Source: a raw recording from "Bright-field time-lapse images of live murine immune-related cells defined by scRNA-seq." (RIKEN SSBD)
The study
Single live mouse cells were filmed in bright field, then isolated by an automated cell picker and profiled by single-cell RNA sequencing, which gave each cell its type. One set covers three cell lines (T cell, leukemia, hematopoietic progenitor), imaged as a mixture (inferred from the file name); another covers primary blood CD4+ T, CD8+ T and B cells.

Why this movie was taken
It is one of many recordings in a collection pairing label-free movies with sequencing-defined cell types, and was not chosen for any event. It shows one cell assigned to the hematopoietic progenitor line. No treatment or stimulus is recorded; medium, temperature and substrate are unknown. Nikon Ti2-E, 20x objective, one focal plane, greyscale; brightness is optical contrast that depends on focus, not a reporter. 30 frames, 1 min apart, 0 to 29 min, none dropped or averaged. The field is 32 x 32 µm, enlarged 4x to 0.08 µm per pixel, so fine detail is limited. The crop appears to be re-centred on the cell in each frame (inferred), so travel cannot be measured.

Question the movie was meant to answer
What do the outline, size and internal texture of this cell look like over 29 min, and do they change?

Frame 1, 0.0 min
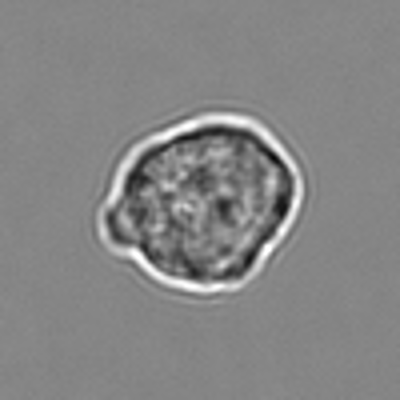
This hematopoietic progenitor line cell is alone in the field, and its cortex is holding a slightly lopsided rather than spherical shape. In such cells generally, a thin actin-myosin cortex under the plasma membrane carries tension and squeezes the cytoplasm. Where the cortex weakens or detaches from the membrane, pressure pushes out a rounded bleb, while local actin polymerization pushes out broader protrusions. Progenitors grow in suspension or loosely attached, and they typically have a large nucleus in a modest rim of cytoplasm.

Here the cell spans about 14 by 17 µm, including its bright refractive edge and the lobe at one end, which is large enough to suit a growing, cycling cell, though size alone cannot give the cycle stage. That rounded lobe, about 4 µm wide and a little over 1 µm tall, bulges from one side with a notch at its base. It is probably a bleb or short protrusion, and one frame cannot say whether it is growing or retracting. The rest of the outline is gently angular. The continuous, sharp boundary and densely granular interior suggest an intact cell; the grains are probably organelles and vesicles, and no nuclear border can be traced with confidence. With no stimulus recorded, the movie tests how much the cell reshapes spontaneously over 29 min.

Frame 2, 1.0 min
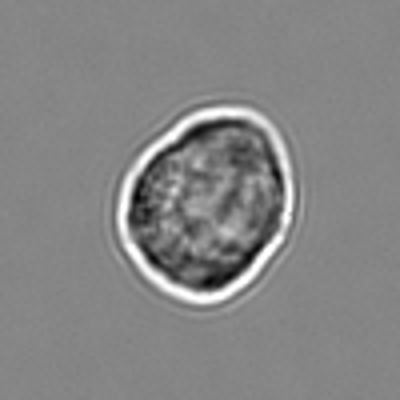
The cell has lost its small side lobe within one minute, and its cortex now runs smoothly across that site. The speed fits a bleb: in other cells, actin and then myosin assemble under a bleb membrane and pull it back in over roughly a minute or two. That makes retraction the likeliest reading, although a short actin-driven protrusion could also withdraw this fast, or the cell could have rolled and carried the lobe out of the focal plane.

The whole body has also reshaped. The axis that ended in the lobe is shorter, about 14 µm instead of 16 to 17, while the cell now extends nearly 16 µm across it, with a shallow dent on one flank. This looks like cytoplasm redistributing under uneven cortical tension rather than a clear volume change. The granules no longer match their earlier pattern, so the contents moved or the cell turned. The brighter rim could mean a rounder, taller cell or just a focus shift.

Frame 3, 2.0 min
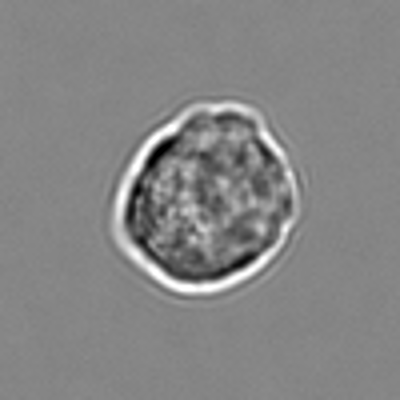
The progenitor's cortex has given way at one end, where the cell now bears a broad, low cap about 6 to 7 µm wide and 2 µm tall, set off by a shoulder on each side. The cap's edge is scalloped into two shallow lobes and its interior is paler and less coarsely granular than the main body. This would suit two neighbouring blebs filling with cytoplasm faster than organelles follow, but a broad actin-driven protrusion could look the same. The fainter rim there suggests a thinner edge or one out of focus.

The cell is no longer overall: its length through the cap is about 15 µm, slightly less than before, while its width has grown by less than 1 µm. The cap therefore probably reflects redistribution, perhaps with its flanks tightening, rather than swelling. A smaller bulge beside a notch on an adjacent flank suggests that cortical weakness is not confined to one site. The finest granules remain mostly on the same side, which argues weakly against a complete roll.

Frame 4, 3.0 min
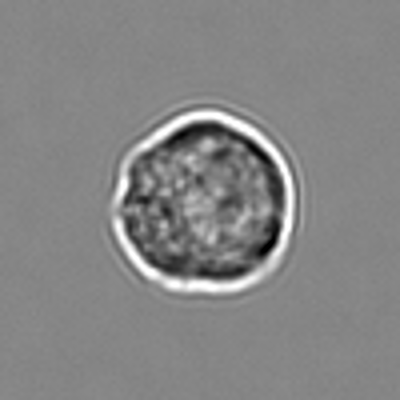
The progenitor has recovered the end that gave way a minute ago: the two-lobed cap and its sharp shoulders are gone, leaving a blunt, smooth apex with a bright, continuous rim. The notch and small bulge on the adjacent flank have also smoothed out. This fits actin and myosin rebuilding under the detached membrane and drawing it in, as at the first lobe, and the roughly one-minute lifetime favours blebs over a sustained protrusion.

The opposite flank has meanwhile become irregular, with a low bulge about 4 to 5 µm wide between a shallow dent and a small notch where the rim thins. The weak site has probably shifted around the cortex, although a partial turn of the cell could have carried the old cap there. Coarse granules reach close to this bulge's edge, unlike in the paler cap, so it may be older or already refilled. The outline is about 0.5 µm smaller in both directions, too little to claim volume loss.

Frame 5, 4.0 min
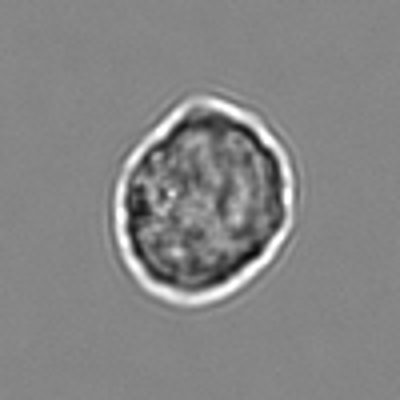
The progenitor has lengthened by about 2 µm in a minute, to nearly 17 µm, while its width is almost unchanged at about 14 µm. The blunt apex has drawn into a taper with straight flanks, and the opposite end has also moved outward as the flank beside it flattened. Uneven cortical tension, squeezing the sides and pushing cytoplasm toward both ends, would produce this. With little narrowing in this plane, the material probably comes from a cell that has become less tall, although a turn could also expose a longer axis; swelling cannot be excluded.

The taper's fainter rim and pale, grain-poor tip suggest a thin edge. Without a neck or shoulders it looks less like a rounded bleb, so actin-driven protrusion is at least as likely here. The irregular bulge and notches have smoothed away, again within a minute. The finest granules remain on the same side, arguing weakly against a full roll; the smoother texture elsewhere may be defocus.

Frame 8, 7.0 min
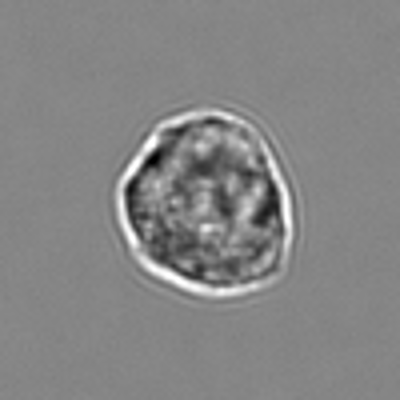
The progenitor has given back its lengthening and moved its protrusive activity to other parts of the cortex. It stayed nearly 17 µm long at 5 min while both flanks drew out into blunt corners, then shortened to about 15 µm by 7 min, with its width back near 14 µm. The taper lasted at least a minute before rounding off by 6 min, which slightly favours actin-driven protrusion there.

At 6 min one flank and the opposite end from the old taper bulged between shallow notches. The flank bulge had a faint rim and a dark line just inside it, possibly cortex left behind as membrane lifted off in a bleb, though this is a guess. Both had flattened by 7 min, when one side became almost straight, ending in a corner with a faint rim.

The smaller outline probably means a taller cell or a turn rather than volume loss. Fine granules still favour the same side, so a complete roll remains unlikely; the coarser texture may reflect focus.

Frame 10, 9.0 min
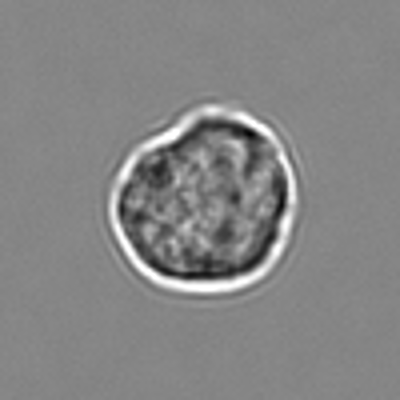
The progenitor becomes somewhat rounder, then its cortex loses that symmetry again. By 8 min the straight side and faint-rimmed corner are gone, leaving a rounded outline about 14 by 15 µm with one slightly pointed end. More even cortical tension would draw the cell in this way. The thicker rim and dark band inside it fit a taller, rounder cell, as suspected at 7 min, though focus could contribute. Two faint slivers outside the rim could be small blebs or thin membrane folds above or below focus.

By 9 min one flank has sunk inward by about 0.6 µm, setting off a broad lobe at the neighbouring end, while the cell has widened to about 15 µm. The lobe's tip hardly advanced, so local contraction beside it, with cytoplasm displaced sideways, explains this better than a new bleb.

A small dark spot lies near the centre in both frames, but the grain pattern around it does not carry over from 8 to 9 min, so moving organelles, a focus change or a turn are all possible. The dark patch near the dent could be an organelle or defocus.

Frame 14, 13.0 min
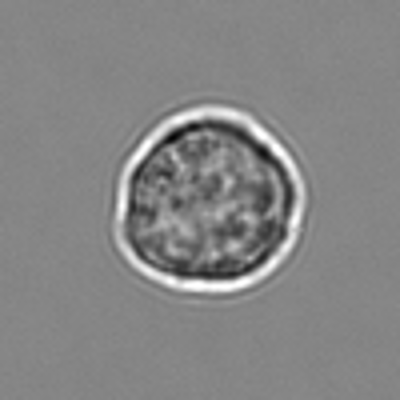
The progenitor's cortex relaxes the dent seen at 9 min and then keeps reshaping the cell more gently. The sunken flank refills almost completely by 10 min, and the lobe beside it merges into the outline, leaving the cell nearly circular through 11 min. This supports local contraction that then let go, because cytoplasm could flow back without any bleb being withdrawn.

Small irregularities still move around the edge: an angular side with a thin rim at 10 min, a flattened opposite flank at 11 min, small breaks in the rim at 12 min, and a blunt corner from 12 to 13 min. None becomes a distinct bleb. The cortex is probably more evenly tensioned, but still contracting unevenly.

The cell narrows in one direction to about 14 µm at 12 min, then returns to roughly 15 µm by 13 min. The wider rim at 13 min suggests a height or focus change, so volume gain is not established. The grain pattern can be followed from 9 to 12 min. Between 10 and 11 min it turns as a whole by about 18° within the plane, so the contents are carried round together and the cell has not rolled over. By 13 min the pattern is lost, along with a pale streak seen at 12 min that may have been a surface fold, so a later roll or focus change remains possible.

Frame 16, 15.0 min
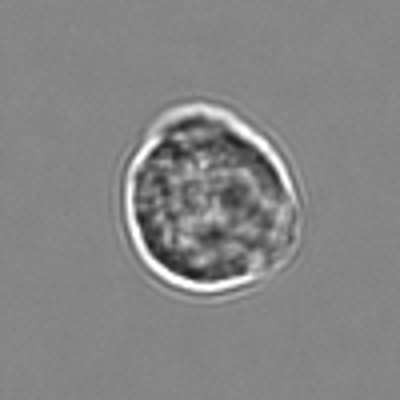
The progenitor's quieter spell ends as its cortex yields at two separate sites. At 14 min the cell is still firmly rimmed but more angular, narrowed to about 14 µm across, with a shallow dent beside one blunt corner. By 15 min that dent has smoothed into a straighter flank, and the edges at both ends of this flank have changed.

At one end sits a low cap about 5 to 6 µm wide, with a faint rim and a notch at its shoulder, resembling the 2 min cap and probably a shallow bleb. At the other, roughly 7 µm of edge has lost its bright rim and become pale and thin, though grains still reach into it. This could be a broad bleb or a flattened, actin-driven protrusion; a local tilt could also dim the rim.

Length stays near 15 µm, so swelling is not evident. Two dark internal patches keep roughly their places from 14 to 15 min, making a roll an unlikely cause.

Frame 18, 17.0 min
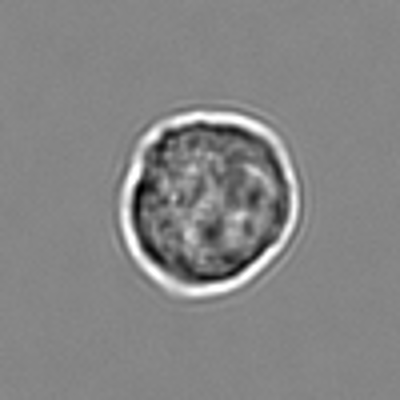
The progenitor reseals both sites that yielded at 15 min, gives way briefly at a third, then closes that too. By 16 min the low cap has been drawn in and the pale, thinned edge has regained a bright rim. Recovery within a minute fits actin-myosin rebuilding and supports bleb-like detachment, although brief actin-driven spreading remains possible at the pale edge.

At 16 min about 4 µm of the formerly straight flank has a faint, broken rim with a dark line just inside it. As at 6 min, this could be membrane lifted off old cortex, but the bulge is slight. By 17 min the rim is continuous there, and a shallow dent on the opposite side has refilled into a blunt corner.

The outline shrinks to about 14 µm each way, then regains nearly 15 µm in length, with no clear volume trend. From 15 to 16 min the contents keep their pattern while turning about 12° in the plane, which argues against a roll; one dark patch is still recognizable at 17 min, though the grains around it have changed. A curved bright line at 17 min, roughly where a fainter arc lay at 15 min, could be part of the nuclear border or a vesicle edge.

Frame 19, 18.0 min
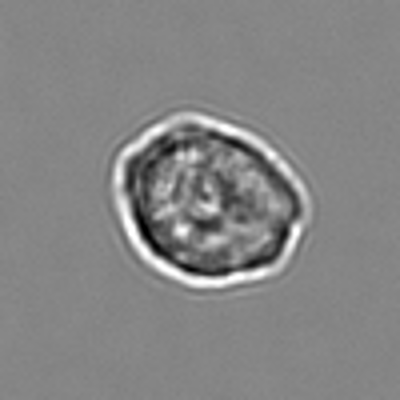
The progenitor's cortex squeezes the cell out of its near-round shape, and both ends of the new long axis yield. Within a minute the cell lengthens to about 16 µm and narrows to roughly 13 µm across. Unlike at 4 min, lengthening comes with clear narrowing, so cytoplasm pushed from contracting flanks toward the ends can explain it without swelling. One flank has straightened, and the opposite one has a slight dent.

One end is now a blunt point with a faint rim and a pale interior, set off by a sharp notch where the bright rim breaks. This is probably a small bleb, though actin-driven protrusion is possible. At the opposite corner, a second dark line runs about 1 to 2 µm inside the edge, a wider separation than at 16 min. It could be old cortex left behind by lifted membrane, or a fold.

The central dark patch roughly keeps its place, but much of the other texture has changed and the curved line has gone, so a partial turn or focus change remains possible.

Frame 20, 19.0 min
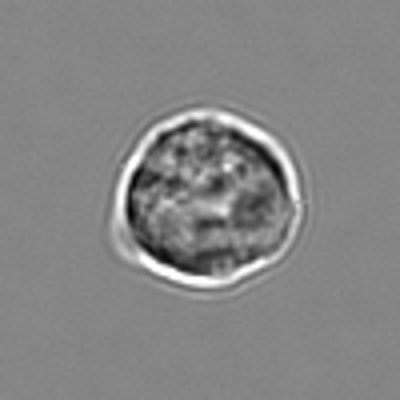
The progenitor's cortex releases its squeeze and the cell rounds back to about 14 to 15 µm each way, undoing the previous minute's lengthening. Cytoplasm has probably flowed back from the ends as the flanks relaxed. The doubled dark line at the old corner has resolved into a single edge, consistent with resealing, though a fold flattening out remains possible.

The cortex yields again at two places. Beside the former blunt point, whose notch has closed, about 5 µm of edge now has a thin, faint rim and a pale interior, bounded by a small break and a shallow dent; this may be a low bleb spreading sideways from the old one. Across the cell, a pale, grain-free crescent about 4 µm long sits outside a dark inner edge that continues beneath it. That is probably membrane lifted off cortex, although a bleb or fold above or below focus could look similar.

The central dark bar and the bright patch beside it roughly keep their places, so a full roll is unlikely.

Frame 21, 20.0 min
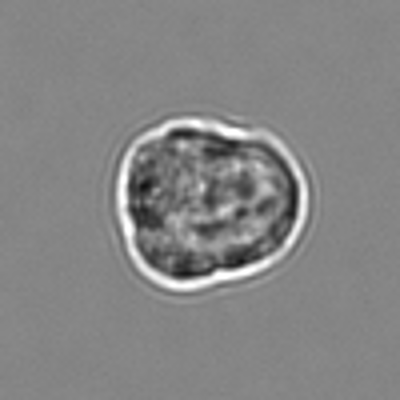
The progenitor's cortex reseals both sites that gave way at 19 min, then draws inward elsewhere. The pale crescent has gone, leaving a single bright rim with only a slight dent nearby. This supports lifted membrane being pulled back, although a fold slipping out of focus remains possible. Across the cell, the faint, thin edge has regained a thick rim and a dark inner band, as expected if actin and myosin rebuilt beneath it.

One previously convex flank has sunk by about 1 µm, ending in a dent beside a small, faint-rimmed shoulder. Local contraction probably pushed cytoplasm aside, and the shoulder could be a starting bleb. A shallow dent on the opposite flank makes the cell slightly waisted, but it is still about 14 by 15 µm, so neither division nor volume change is indicated.

The central dark bar holds its place, arguing against a full roll. A broad dark patch nearby now appears as separate spots, through organelle movement or a focus change.

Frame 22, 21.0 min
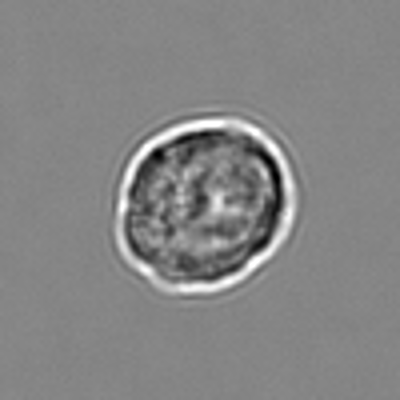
The progenitor's cortex lets go of the flank that sank at 20 min, while the cell probably turns within the plane. That flank moves out by nearly 1 µm into a smooth, convex edge, and the faint-rimmed shoulder beside it merges without growing. As at 10 min, this fits a local contraction letting go and cytoplasm flowing back, and it argues against the shoulder having been a developing bleb. The cell does not round up: it is still oval, about 15.4 by 13.7 µm, but its long axis has swung by about 40°. Turning the previous outline by about 30° matches the new one much better than leaving it in place, and the grains agree weakly, so rotation explains the change at least as well as new squeezing. The waist has not deepened, so division remains unsupported.

The cortex is still uneven across the cell. One shallow dent persists there, and farther around a notch borders a low, faint-rimmed bulge about 2 to 3 µm long, perhaps a starting bleb. The notch could be a small earlier dent carried round by the turn.

The central dark bar is fainter, and the separate dark spots beside it can no longer be picked out. Organelles may have moved, or the focus may have changed. A fine pale arc now runs inside one side, perhaps part of the nuclear border.

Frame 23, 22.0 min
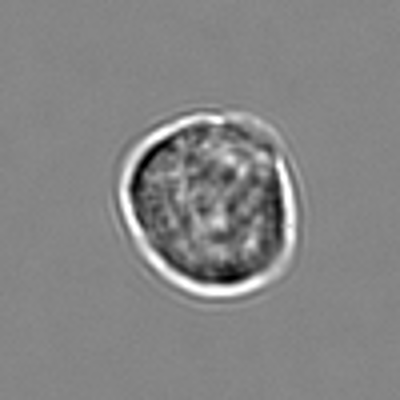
The progenitor's cortex gives way on the side opposite last minute's notch, producing one of the clearest bleb-like caps so far. About 5 µm of edge has lost its bright rim, and a pale, grain-free crescent roughly 1 µm deep lies outside a broken dark inner line. The intact rim stops abruptly at both ends of the crescent. Membrane lifted off old cortex, filling with fluid before organelles can enter, would look like this; a thin actin-driven protrusion is less likely but possible.

Elsewhere the cortex has tightened. The notch and low bulge seen at 21 min have smoothed into a nearly straight flank, so that possible bleb did not grow, and the old dent has filled out into a blunt, faint-rimmed corner. Flank tension may have helped drive the cap. The cell is about 14 by 15 µm, with no clear swelling.

The central dark bar has given way to scattered spots, and the pale arc is gone, so a partial turn or focus change is now harder to exclude.

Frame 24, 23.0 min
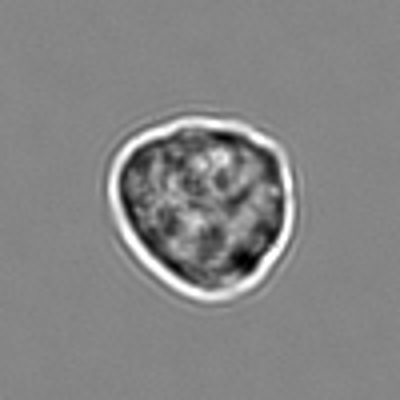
The progenitor's cortex recaptures the bleb-like cap within a minute and draws in the neighbouring corner. The pale crescent and broken inner line have been replaced by one continuous bright rim with a dark band beneath it and a faint dent. The cap was absent at 21 min and gone by 23 min, so it lasted less than two minutes, which fits membrane lifting off and being pulled back by new actin and myosin better than sustained protrusion.

The faint-rimmed corner farther around has sunk by about 0.4 µm into a shallow dent, with a very dark patch just inside. Local contraction probably made the dent; the patch could be crowded organelles or, as at 9 min, a defocus effect. The opposite side has become blunter and broader, leaving a rounded triangle about 15 µm each way, so displaced cytoplasm explains the reshaping without clear swelling.

Internal texture is coarser and mostly rearranged, through organelle movement, focus or a partial turn. Fine grains still favour the same side, but only slightly, arguing weakly against a full roll.

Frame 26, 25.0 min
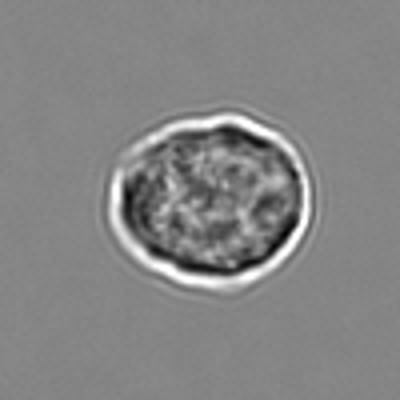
The progenitor's cortex squeezes the cell from a rounded triangle into an oval, then yields near one end. By 24 min the broad apex has been drawn in, the dent seen at 23 min has refilled, and the cell has narrowed by about 1 µm while starting to lengthen. As at 18 min, flank tension pushing cytoplasm toward the ends explains this step without swelling. By 25 min it is about 16 µm long and 14 µm wide, having lengthened without narrowing further. Its outline now covers about 8% more area than at 24 min, so squeezing alone is not enough; the cell has probably become less tall, although a focus change could contribute.

At 24 min one end has a thin, faint rim with grains right up to it, probably cortex stretched by that flow; its rim is more even a minute later. By 25 min about 3 µm of edge near the opposite end has a faint, broken rim over a pale interior, perhaps a starting bleb. A small corner between shallow dents on one flank suggests uneven contraction.

The very dark patch vanishes with its dent, so it was probably defocus or transient crowding of organelles. The rest of the grain pattern is unusually persistent: it turns by roughly 12° within the plane from 23 to 24 min, then stays in place to 25 min. The cell therefore lengthens without rolling, with its contents largely held in place.

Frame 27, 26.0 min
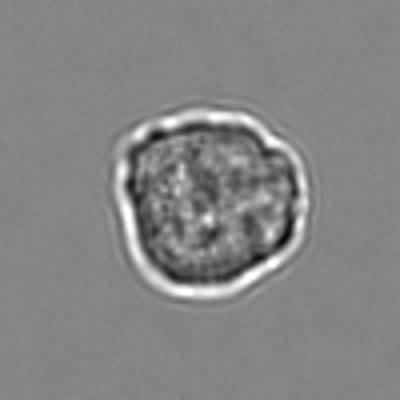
The progenitor's cortex releases its squeeze: the cell shortens by nearly 1 µm along its old axis and widens by about 1 µm, to roughly 15.5 µm each way. As at 19 min, cytoplasm has probably flowed back from the ends as the flanks relaxed, while the cell turns a little within the plane. Its outline is slightly larger in area than a minute ago, which probably means a flatter cell or a focus change rather than real swelling. The release is uneven, leaving an angular outline with a small notch on one flank and a shallower dent on the other, which together set off a broad lobe at one end. The lobe's tip has not advanced and grains fill it, so local cortical tension at its base explains it better than a new bleb. The dents are too shallow to suggest division.

The possible starting bleb near the opposite end has not grown into a cap. Its edge is now a blunt corner with a faint, beaded rim over a continuous dark inner line, probably partly resealed cortex.

The texture is softer, but the grain pattern of the previous minute is still recognizable, turned as a whole by about 18°. The contents have therefore been carried round together, and a full roll is unlikely.

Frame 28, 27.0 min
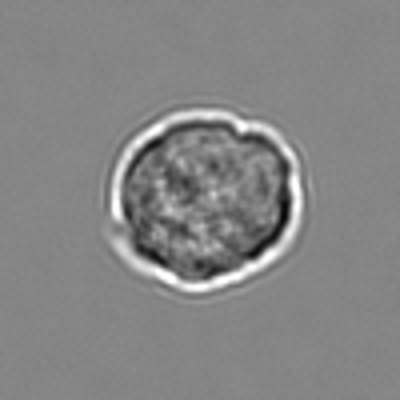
The progenitor's cortex smooths out the corner that was resealing at 26 min, then probably yields on the flank next to it. The beaded rim at the old corner is now an even, rounded edge, which suggests its cortex has been rebuilt. Farther along, the bright rim breaks at a small step, and about 4 to 5 µm of edge beyond it is faint and slightly raised over a continuous dark inner line. This resembles a shallow bleb starting over old cortex, although a membrane fold out of focus is possible.

The notch on the opposite flank persists but lies about 2 to 3 µm farther around, roughly 20° of the edge, so the lobe beside it is broader. The cell has probably turned within the plane, because its grains also match the previous minute best after a turn of about 27° in the same direction, though the match is imperfect. The other dent has flattened instead of moving with the notch, so the cortex was also reshaping.

Size stays near 15 µm each way, not counting the raised edge. The pale internal streak can no longer be picked out, perhaps through focus.

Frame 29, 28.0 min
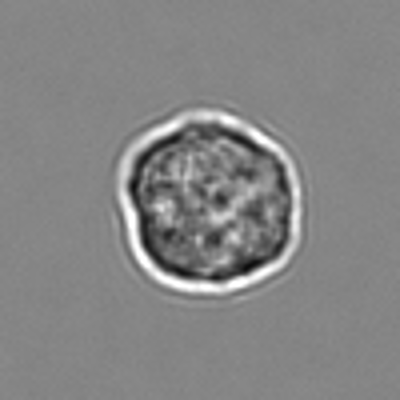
The progenitor's cortex reseals the flank that yielded at 27 min and pulls it slightly inward, so the cell narrows by a little under 1 µm to about 14.5 µm each way. The step and faint, raised edge have given way to a continuous bright rim over an even dark band, with a shallow dent just above the old break. Recapture within a minute supports the shallow-bleb reading, with actin and myosin probably rebuilding beneath the membrane, although a fold slipping out of focus remains possible.

The sharp notch on the opposite flank has opened into a nearly straight, faintly concave edge, and the lobe beside it has merged into the outline. That contraction has probably relaxed or spread along the cortex. Between two straightened flanks, one end is now a blunt corner with a slightly dimmer rim and grains close to it, so displaced cytoplasm explains it better than a fresh bleb.

The more continuous inner band fits a rounder, taller cell, or a focus change. Internal texture is again rearranged, so a partial turn cannot be excluded.

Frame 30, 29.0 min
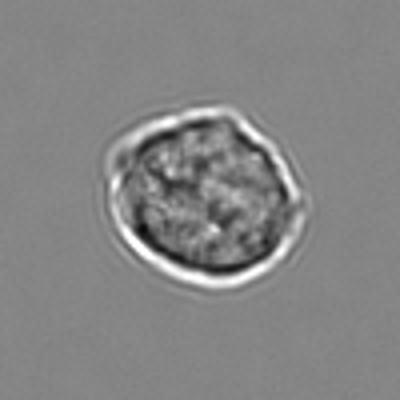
The progenitor's cortex squeezes the cell into an oval again, and both ends of the new long axis yield. The cell lengthens by nearly 1.5 µm to about 16 µm while narrowing obliquely by roughly 1 µm, so displaced cytoplasm explains the change without swelling, as at 18 and 25 min.

At one end, the shallowly dented edge from 28 min now bulges outward as a pale crescent about 4 to 5 µm long and 1 µm deep, outside a broken dark inner line. It is probably a bleb over old cortex, perhaps where the cortex was only recently rebuilt; the dark spot at its corner could be an organelle or a fold. At the other end, the rim breaks at a small step beside a faint bulge about 2 µm long, possibly a second bleb. The flank between is tauter and ends in a sharper corner.

Granules are rearranged again, so a partial turn remains possible. The recording ends with the cortex still active: repeated, mostly reversible reshaping, with no division or clear lasting size change.

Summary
This hematopoietic progenitor line cell keeps a closed, granular body while its cortex repeatedly tightens, yields and recovers. In cells generally, actin-myosin tension pressurizes the cytoplasm. Membrane can lift off as a bleb where the cortex detaches, until actin and myosin rebuild beneath it, with retraction taking about 1 to 2 min [PMC4632591].

A small lobe present at 0 min is gone by 1 min, and a two-lobed cap appears at 2 min and is gone by 3 min, when the cell is almost circular. It lengthens into a taper at 4–5 min, dents at 9 min, is nearly circular again at 10–11 min and then reshapes gently until 14 min. From 15 min, faint or pale edges appear at several sites and usually recover within a minute. The clearest cap, at 22 min, is absent at 21 and 23 min. The cell also becomes oval at 18, 25 and 29 min. At 18 and 29 min it narrows as it lengthens, so contracting flanks probably displace cytoplasm toward its ends; at 25 min the outline also enlarges, so flattening or focus must contribute. It rounds up after the first two, and the recording stops at the third. No division or sustained spreading appears.

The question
The movie answers the question partly. The outline changes clearly: lobed at 0 min, nearly circular at 3 and 10–11 min, a rounded triangle at 23 min and oval at 18 and 29 min, with mostly reversible changes. Projected size stays around 13–17 µm. The projected area fluctuates between about 160 and 190 µm² and ends within 2% of its starting value, so no lasting growth or shrinkage is visible. One focal plane cannot reveal height or volume. The interior stays granular, and its pattern is largely lost between many frames. In some intervals it can be followed: it stays in place at 9–10 and 24–25 min, and turns as a whole within the plane by about 10–20° at 10–11, 15–16, 23–24 and 25–26 min. Part of the apparent rearrangement is therefore the cell or its contents turning. Where the pattern is lost, the movie cannot separate organelle movement from focus or rolling, and no nuclear border can be traced reliably. Likewise, blebs are inferred from shape and lifetime, without direct evidence of membrane detachment.

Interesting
1. The cell forms pale, grain-poor crescents outside a dark inner line at 19, 22 and 29 min. These could be blebs over old cortex. I am moderately confident for 22 min and less so for the others, since folds could look similar. Imaging membrane and F-actin together every few seconds, with and without myosin inhibition, would test this.

2. The contents turn back and forth within the plane, by about 18° one way at 10–11 and 25–26 min and about 12° the other way at 15–16 and 23–24 min. The cell may be swivelling on a loose attachment, or the cytoplasm may be pulled round by uneven cortical contraction. Confidence in the turns is good, but in the cause low. They also mean that the similar opposite ends that yield at 18 and 29 min need not be the same cortex. Longer 3D imaging of cortical actin, myosin and ezrin, with a surface landmark, would show whether the cell or only its contents turn, and whether weak sites recur.

3. The cell keeps its finest granules, relative to coarser texture, mostly on one side, in nearly every frame. This might reflect lasting organelle polarity. Other cells in the collection show biases toward different sides, so one fixed optical fault is unlikely to explain it, but defocus or tilt of this cell could. Confidence is low to moderate. Nuclear, centrosome, mitochondrial and lysosomal labels in z-stacks would test it.

